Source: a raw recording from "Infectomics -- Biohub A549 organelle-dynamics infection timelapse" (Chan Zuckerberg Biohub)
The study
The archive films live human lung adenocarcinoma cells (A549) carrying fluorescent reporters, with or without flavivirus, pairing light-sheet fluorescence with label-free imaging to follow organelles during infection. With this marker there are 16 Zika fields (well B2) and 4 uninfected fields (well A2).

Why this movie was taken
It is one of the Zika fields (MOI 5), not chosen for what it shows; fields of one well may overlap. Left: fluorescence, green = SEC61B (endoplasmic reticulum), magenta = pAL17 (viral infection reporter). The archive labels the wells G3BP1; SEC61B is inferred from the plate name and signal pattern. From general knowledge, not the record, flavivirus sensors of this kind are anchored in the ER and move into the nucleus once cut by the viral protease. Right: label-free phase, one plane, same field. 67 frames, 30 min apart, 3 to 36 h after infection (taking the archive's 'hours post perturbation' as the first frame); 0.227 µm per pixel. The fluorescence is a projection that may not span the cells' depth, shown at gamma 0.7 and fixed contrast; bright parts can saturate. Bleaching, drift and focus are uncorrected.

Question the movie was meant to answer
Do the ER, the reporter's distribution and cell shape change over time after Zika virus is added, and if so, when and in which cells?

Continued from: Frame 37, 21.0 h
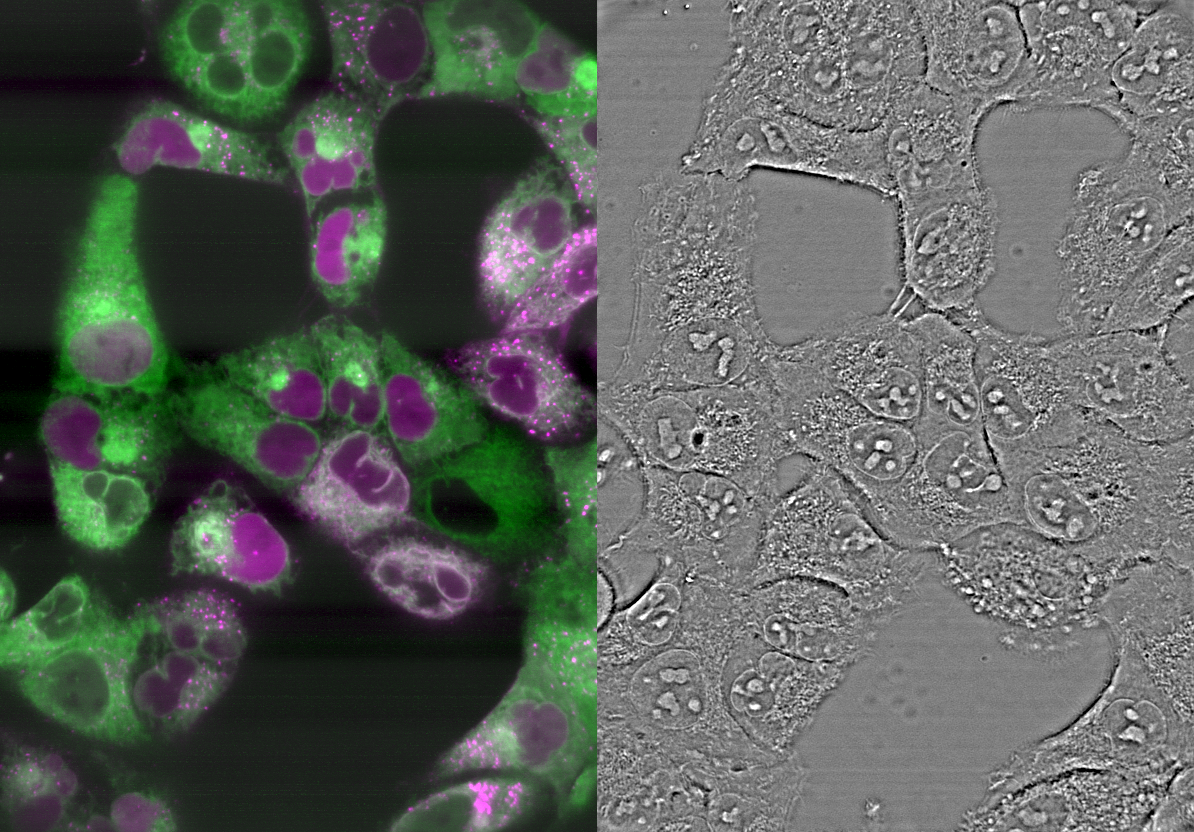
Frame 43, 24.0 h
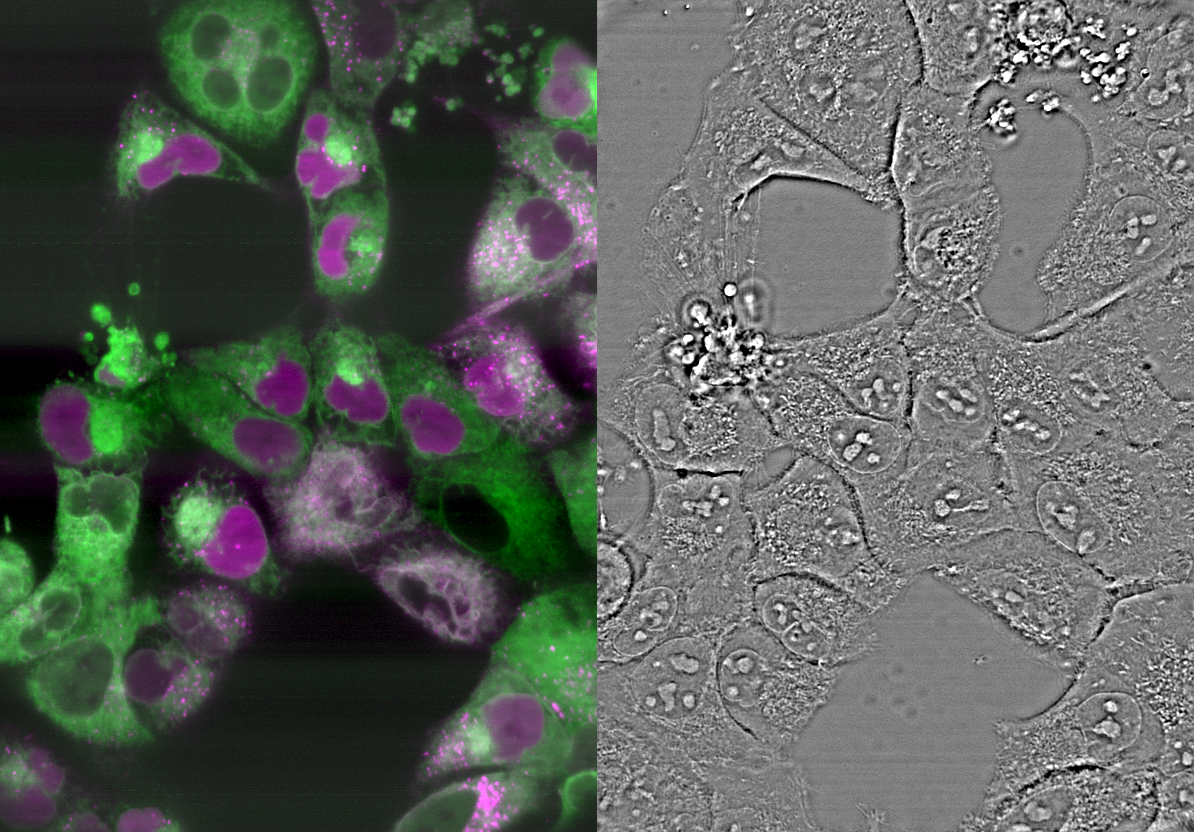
Two cells die abruptly between 23.5 and 24 h. The tall cell, still spread at 23.5 h, collapses into SEC61B-containing blebs and fragments, leaving thin strands where it had been attached, and a cell at the upper edge breaks up similarly. This fits apoptosis, though neither caspase activity nor membrane integrity is reported here. The tall cell's ER had condensed into a bright patch against its nucleus from about 22.5 h, and its pAL17 had shifted to the nucleus: dimmer there than in the cytoplasm until about 17 h, it was brighter there by 20 h and about one and a half times as bright at 23.5 h. Infection of this cell is therefore plausible despite heavy overlying ER. The upper-edge cell showed neither change, its pAL17 staying in puncta. Zika may have triggered death, but an uninfected field also contains an abrupt fragmentation, so single deaths cannot be attributed.

In the candidate cell, the ER ring fills into a dense mass pressed against the pAL17-rich nucleus, and the cell below the tall one shows a similar enlarging mass, probably replication membranes. The upper-left cluster patch disperses from about 22 h, while its nucleus stays pAL17-rich. The granular cell below the cluster re-spreads, indicating that its contraction was reversible.

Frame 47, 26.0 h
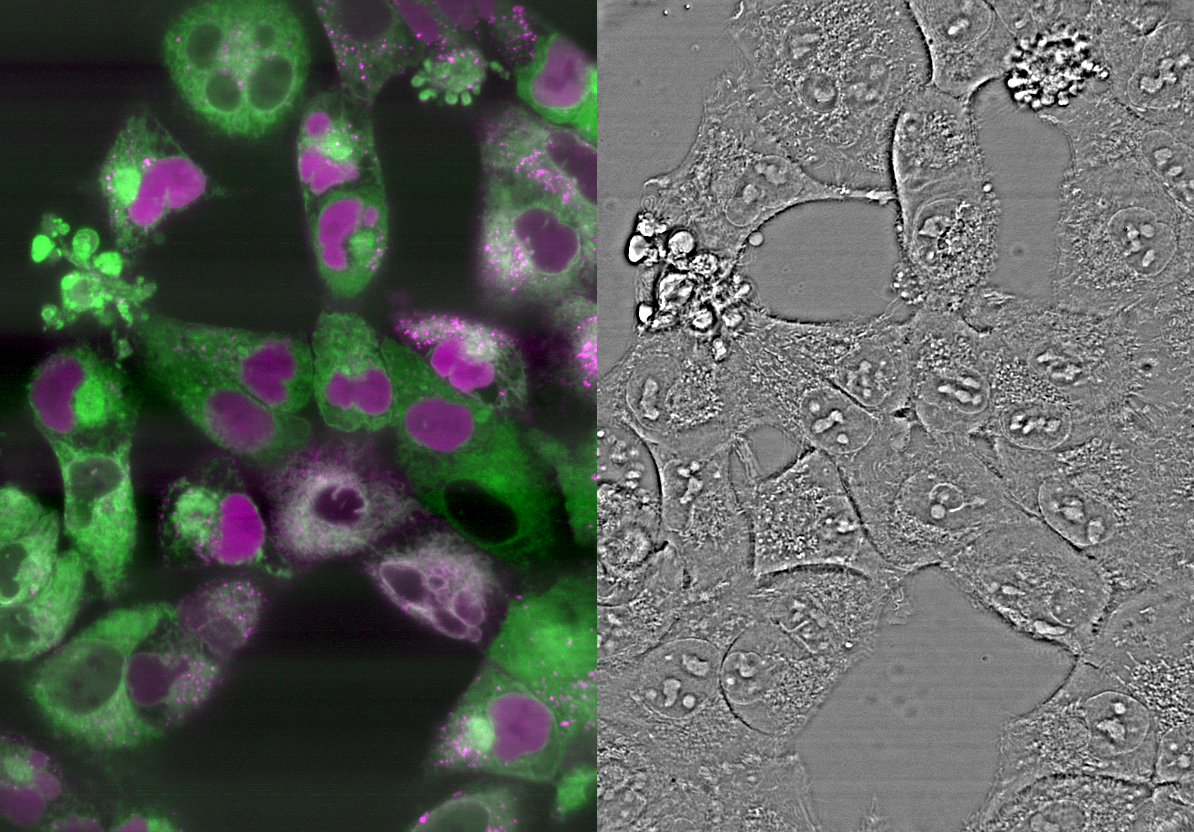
The ER is now remodelling in opposite directions in different cells. In the upper-middle cluster cell, the compact SEC61B body shrinks from 25 h and is gone by 26 h, leaving evenly spread ER. Yet its nuclear pAL17 has doubled since 21 h with little overlying SEC61B, so signs of protease activity grow even as the body disperses. Its loss does not argue against infection; a mobile gathering of ER around the centrosome, viral or not, would behave this way.

In the candidate cell and the cell below the dead tall one, by contrast, the juxtanuclear mass persists and keeps the nucleus indented. The candidate's mass looks coarser, its outlying ER is reduced to sparse strands, its nucleus is flattened into a D shape, and its margin draws into corners by 26 h. This remains the best evidence for viral ER reorganisation, perhaps with cell stress.

The tall cell's remains swell into SEC61B-rimmed, hollow-looking bodies, possibly secondary necrosis after apoptosis, while the upper corpse compacts. Around both, neighbours survive, so death has not spread.

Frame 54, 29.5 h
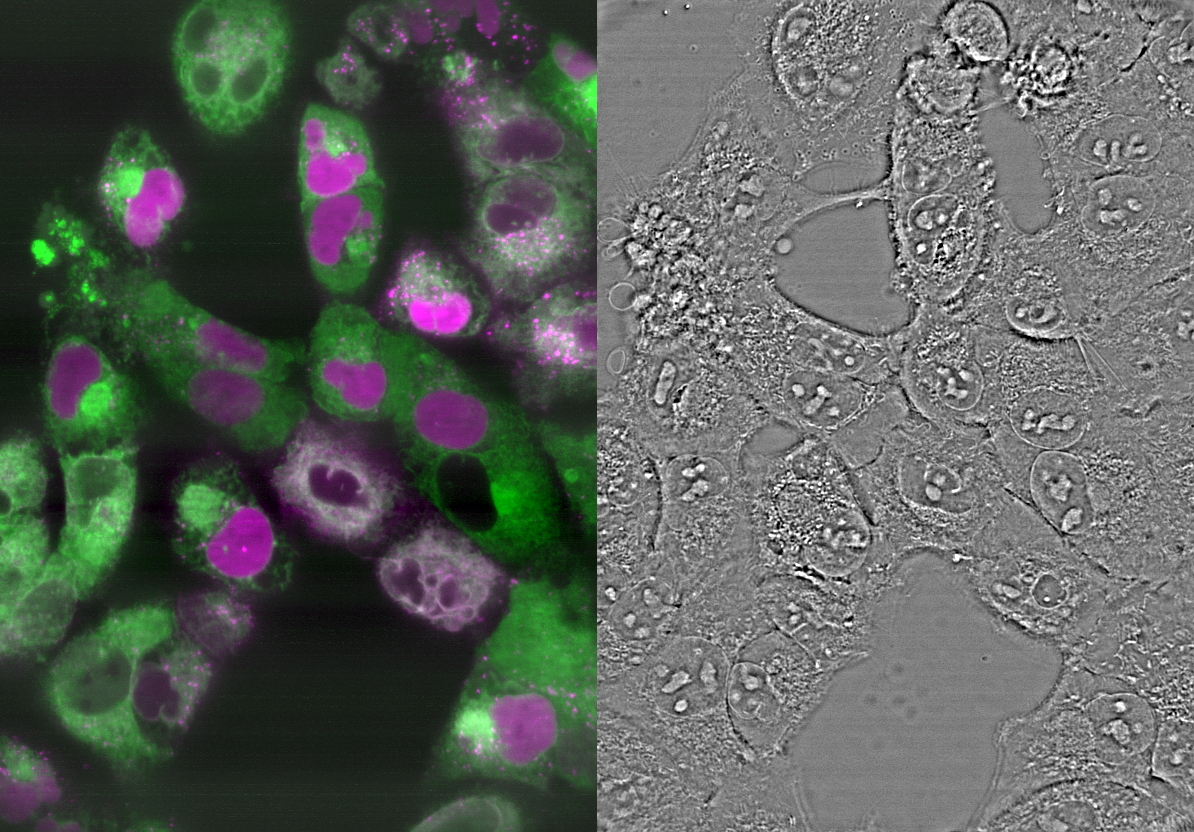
Zika-exposed cells now follow different fates side by side. Next to the upper corpse, a cell with weak nuclear pAL17 is rounding by 28 h, is spherical by 29 h and is two daughters by 29.5 h, so some cells still cycle late in the experiment.

A strongly labelled cell that moved in from the right edge contracts instead from about 28 h, leaving retraction fibres. It probably descends from the heavily labelled edge cell that divided earlier. Its bilobed nucleus stays intact and its pAL17 doubles between 26 and 29.5 h. The nuclear signal was already rising while the cell was spread, so cleaved reporter is accumulating, although a thicker, compacted cell would also look brighter. Cytopathic contraction is likelier than mitosis so far.

The upper daughters' and upper-middle cluster cell's nuclei also gain pAL17. The candidate's juxtanuclear ER mass persists, but its nucleus is round again by 27 h, so the flattening at 26 h was reversible. Its cornered outline draws in to an oval by 29 to 29.5 h, probably from weakened adhesion.

A SEC61B patch also brightens beside a nucleus almost devoid of pAL17; with so little reporter, its infection status cannot be read. The tall cell's swollen remains collapse into granular debris and lose most SEC61B.

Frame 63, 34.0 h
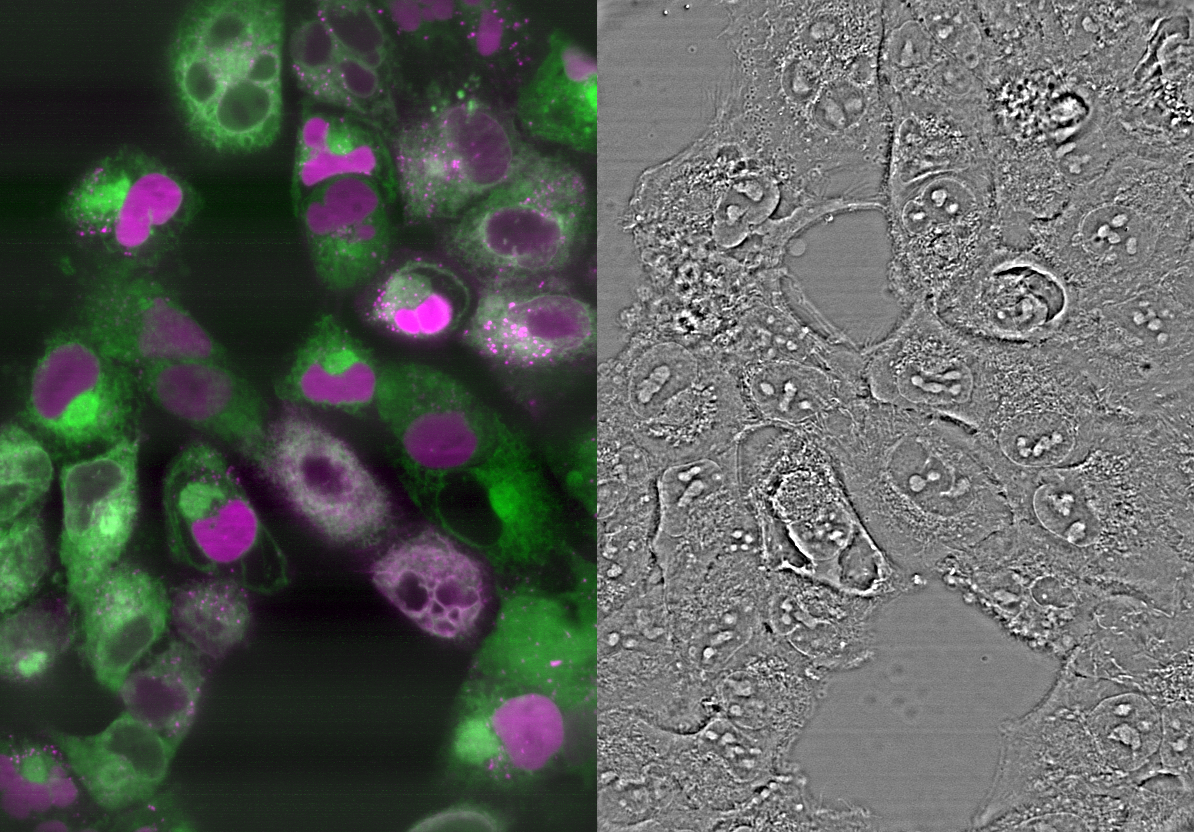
Two cells with strongly pAL17-filled nuclei now show a shared late change: they contract and develop large clear spaces bounded by thin SEC61B-positive membrane. In the candidate cell these spaces open beside the nucleus by about 32.5 h, while its ER mass and pAL17-rich nucleus persist. The bilobed cell that came from the right edge has a wide clear space around its compact body by 34 h; its intact nucleus after hours of contraction makes mitosis unlikely. Similar spaces are common in another field of this Zika well and were not seen in the sampled uninfected frames. In other cells Zika causes ER-derived vacuoles with paraptosis-like death (PMC6971992), which may be happening here, though blebs or fluid-filled blisters could look similar. Neither cell has yet fragmented.

The upper-middle cluster cell regathers its SEC61B patch from 30.5 to 31 h and its nucleus becomes indented, now with a pAL17-rich nucleus, so viral membranes are plausible. Nuclear signal can also fall: the small upper-sheet cell loses about a third between 29.5 and 34 h while the candidate's holds.

Division continues elsewhere: a SEC61B-rich cell with little nuclear pAL17 contracts by 31 h, is two cells by 32 h, and both have re-spread by 34 h.

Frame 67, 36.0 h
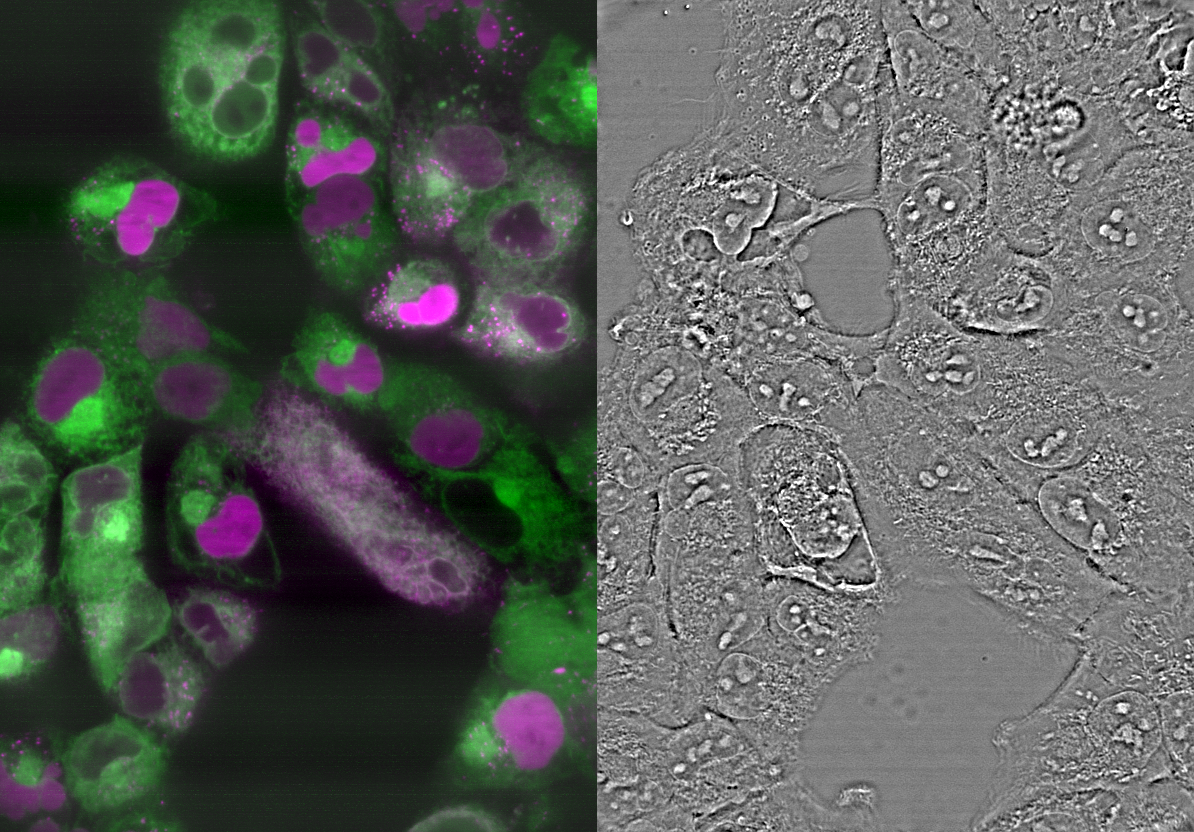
The bilobed, contracted cell from the right edge partly recovers: its clear space narrows by 35 h and is essentially gone by 36 h as phase shows the cell flattening, although its nucleus stays intensely pAL17-rich. A reversible bleb or fluid-filled blister therefore fits better than lasting paraptosis-like vacuolation. The candidate cell keeps its thinly bounded spaces, ER mass and pAL17-rich nucleus, so viral remodelling remains plausible there.

In the upper-middle cluster cell, the nucleus goes from crescent to deeply notched around its persistent SEC61B patch, probably deformed by packed membrane or its cytoskeletal surroundings.

Two cells whose pAL17 remains mainly in the ER extend toward each other, touch by 35.5 h and look continuous by 36 h. Contact or overlap is likelier than proven fusion. Their dim nuclei suggest largely uncut sensor, so abundant reporter alone does not fill a nucleus. At 36 h, probable infection remains uneven between cells. The uninfected fields contain few bright pAL17 nuclei and few compact SEC61B bodies at this age, which ties both changes to the Zika well, although only one well of each was filmed.

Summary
SEC61B marks the ER, where Zika makes and replicates its genome. pAL17 probably starts anchored there and sends a fragment into the nucleus when viral protease cuts it. At 3 h the ER is mostly reticular, and several nuclei already hold pAL17, a baseline also present without virus. Until about 13.5 h, division and migration dominate, and apparent nuclear changes mostly follow ER moving over nuclei. From about 12 to 20 h, nuclear pAL17 rises in one undivided cell after another: left edge, candidate, then most of the cluster. From 13.5 to 24 h, SEC61B gathers into masses beside several indented nuclei, plausibly replication membranes; some disperse, and one re-forms by 31 h. Two cells fragment at 23.5 to 24 h, probably by apoptosis, while others still divide at 29.5 and 32 h. From 28 h a few pAL17-rich cells contract. The candidate opens membrane-bounded spaces by 32.5 h and keeps them to 36 h; a bilobed cell from the right edge opens a similar space that closes.

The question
The movie, with the uninfected fields, answers this largely yes. Nuclear pAL17 rises two- to several-fold in many cells while SEC61B over those nuclei stays low, so overlying ER does not explain it. Most rises begin between 12 and 20 h; the upper-middle cluster cell follows at about 22 h. Bright nuclei increase in this field and more so in another field of the Zika well, but become few in four uninfected fields, where nuclear signal fades. Compact SEC61B bodies also become scarce without virus but persist here. Contraction and clear spaces come later, from 28 h, in only some cells. Other cells keep dim nuclei, spread normally and divide. The order fits protease activity and ER remodelling at about the same time, then shape change. In the upper-middle cell the ER body came before the nuclear rise. Each condition is a single well, and no viral protein or RNA is labelled.

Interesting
Two neighbours rich in ER-bound pAL17 fold their nuclear envelopes from early on, yet their nuclei are dim at 36 h. Folded and lobed nuclei also occur in uninfected cells, so virus is not needed; overexpressed membrane sensor or crowding may deform the envelope. I am confident of the folding, not its cause. Comparing sensor dose in uninfected cells would test this.

The upper-middle cluster cell gathers a SEC61B patch by 20 h, loses it by 26 h and regains it by 31 h, while its nuclear pAL17 climbs about threefold from 21 to 30.5 h. In other cells the viral compartment forms around the centrosome (PMC13517270), so the patch may be a young, mobile version. Reversibility is fairly certain; identity is not. Centrosome and double-stranded RNA markers, plus microtubule disruption, would help.

The tall cell dies about an hour after its ER condenses, with pAL17 already shifted to its nucleus, while cells with much richer nuclei survive. The upper-edge cell dies without either change, and one uninfected cell fragments at about 26.5 h. Death may therefore reflect infection, ER stress or background loss. Caspase and ER-stress reporters with viral staining, across infected and uninfected fields, would test it.

